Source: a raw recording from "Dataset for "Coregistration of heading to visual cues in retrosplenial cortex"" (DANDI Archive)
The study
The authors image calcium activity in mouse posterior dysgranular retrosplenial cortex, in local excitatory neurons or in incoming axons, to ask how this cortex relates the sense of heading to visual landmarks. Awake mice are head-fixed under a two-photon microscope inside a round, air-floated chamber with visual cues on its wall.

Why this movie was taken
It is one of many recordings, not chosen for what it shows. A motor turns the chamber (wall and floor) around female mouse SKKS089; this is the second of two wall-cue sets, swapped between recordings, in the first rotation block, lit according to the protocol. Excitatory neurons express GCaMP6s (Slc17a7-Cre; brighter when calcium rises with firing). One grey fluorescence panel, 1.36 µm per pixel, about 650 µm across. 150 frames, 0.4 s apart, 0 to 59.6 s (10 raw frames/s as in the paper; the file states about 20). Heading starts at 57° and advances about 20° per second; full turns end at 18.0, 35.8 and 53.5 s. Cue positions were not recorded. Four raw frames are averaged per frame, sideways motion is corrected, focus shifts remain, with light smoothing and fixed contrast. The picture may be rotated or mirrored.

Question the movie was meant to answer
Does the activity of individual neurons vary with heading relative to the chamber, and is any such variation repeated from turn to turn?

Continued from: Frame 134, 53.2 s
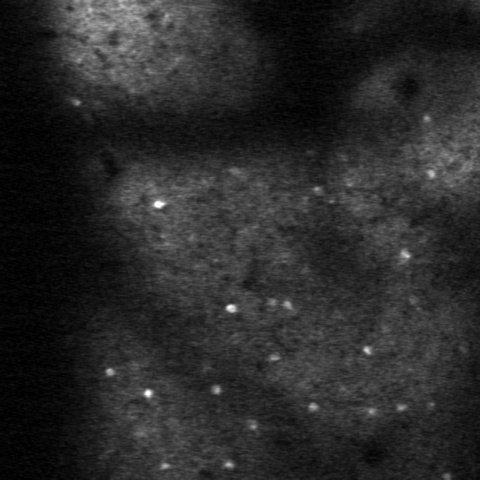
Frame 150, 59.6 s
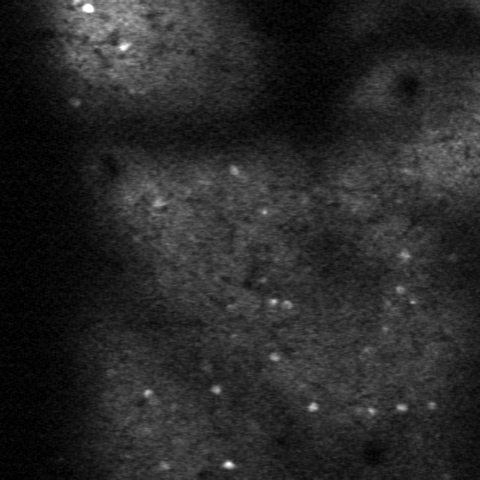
Some of these neurons probably fire while depth changes little, from about 51° to 110°. The lowest cell brightens from 53.6 s and stays bright, saturating strongly by 56.8 s. The upper left-of-centre neuron lasts past 55.2 s and then fades, while the neuron above the cell below centre has already dimmed. A lower-central cell saturates by 91° and later dims. Two upper-left neurons brighten by about 56.0 and 57.6 s, the later one as slow drift begins.

By 58.4 s, near 156°, a brief depth excursion is more likely: several upper-central and right-hand cells appear and the neuron above the lower-left pair is nearly lost. One cell below centre saturates as its neighbour 20 µm away almost vanishes. By 58.8 s much of this has reversed, and at 59.6 s, near 180°, the lower-right row is still visible.

The return is partial: the upper left-of-centre neuron recovers only in part and fades again, its lower partner is all but absent, and the right lower-left neuron stays dark. It comes some 20–30° earlier than in the first two turns, so chamber-linked motion remains loosely supported. Over just over three turns the main change in firing was the lasting one after 32 s, not a pattern repeated by heading; tuning is unresolved, not excluded.

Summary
Excitatory retrosplenial neurons admit calcium when they fire, which brightens GCaMP6s; in rats, head-direction cells here are tuned over about 50° (PMC6124005). Only a scattered minority of cell bodies were bright at any time. Two processes changed which ones. First, the cortex repeatedly moved in depth: it drifted gradually until another layer was in focus at 6.0, 15.2, 24.4, 31.6 and 50.8 s, then snapped back within about a second, with a brief, weaker excursion at 58.4 s. The one expected near 42 s did not occur. Neuropil texture, which calcium alone should not rearrange, marks these moves.

Second, firing changed. At 32.4–33.2 s about three times as many neurons became bright as just before, including many never evident earlier. Over the next seconds, several neurons that had dominated the first two turns faded, and the lower left-of-centre neuron and the right lower-left neuron did not regain their former brightness, even when texture showed the same layer back in focus. The upper left-of-centre neuron resumed at 43.6 s. After each of five abrupt returns many cells dimmed to about half in one to two seconds with little texture change, so calcium clearing after shared activity is likelier than settling.

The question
Brightness of individual neurons varies during rotation, but no convincing heading tuning repeats. Some patterns recur because depth recurs. Among frames of matched neuropil texture in the first 32 s, the pattern of active cells was about as similar at opposite headings (correlation about 0.75) as at like headings (about 0.69). Between frames before and after 32 s it fell to about 0.3, whatever the heading.

Single neurons agree. Two lower-left neurons brightened together near 65° in the first two turns, but neither did so clearly in the third or fourth. An upper-left neuron was dark near 140° in the first turn and saturated in the second at a similar depth. Just over three turns, saturated cells and coupling of depth to heading mean that tuning is unresolved, not excluded.

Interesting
1. *The active ensemble was replaced after 32 s.* The burst and lasting turnover could reflect a change in arousal, running or attention, or a response to the chamber; a small depth difference probably adds some cells at first. Confidence is fairly high that firing changed, low about why. Body and pupil video, and many more turns, would test it.

2. *Cortical motion loosely follows rotation.* Abrupt returns fell near 185–205° and 348–18°, with one missing and a last, early one near 165°. Two other recordings from this mouse show no comparable half-turn texture change, so rotation alone does not force it; posture or running is plausible, since axial shifts of several micrometres occur in behaving mice (PMC7318612). An activity-independent red label and body video would separate these causes.

3. *Neighbouring neurons diverge.* Near 69° (36.4 s) one lower-central cell saturates while another about 20 µm away does not, and from 43.6 s the upper left-of-centre neuron is bright while its lower partner is dark at steady depth. This suggests separate inputs. Confidence is moderate; volumetric imaging without saturation would test it.

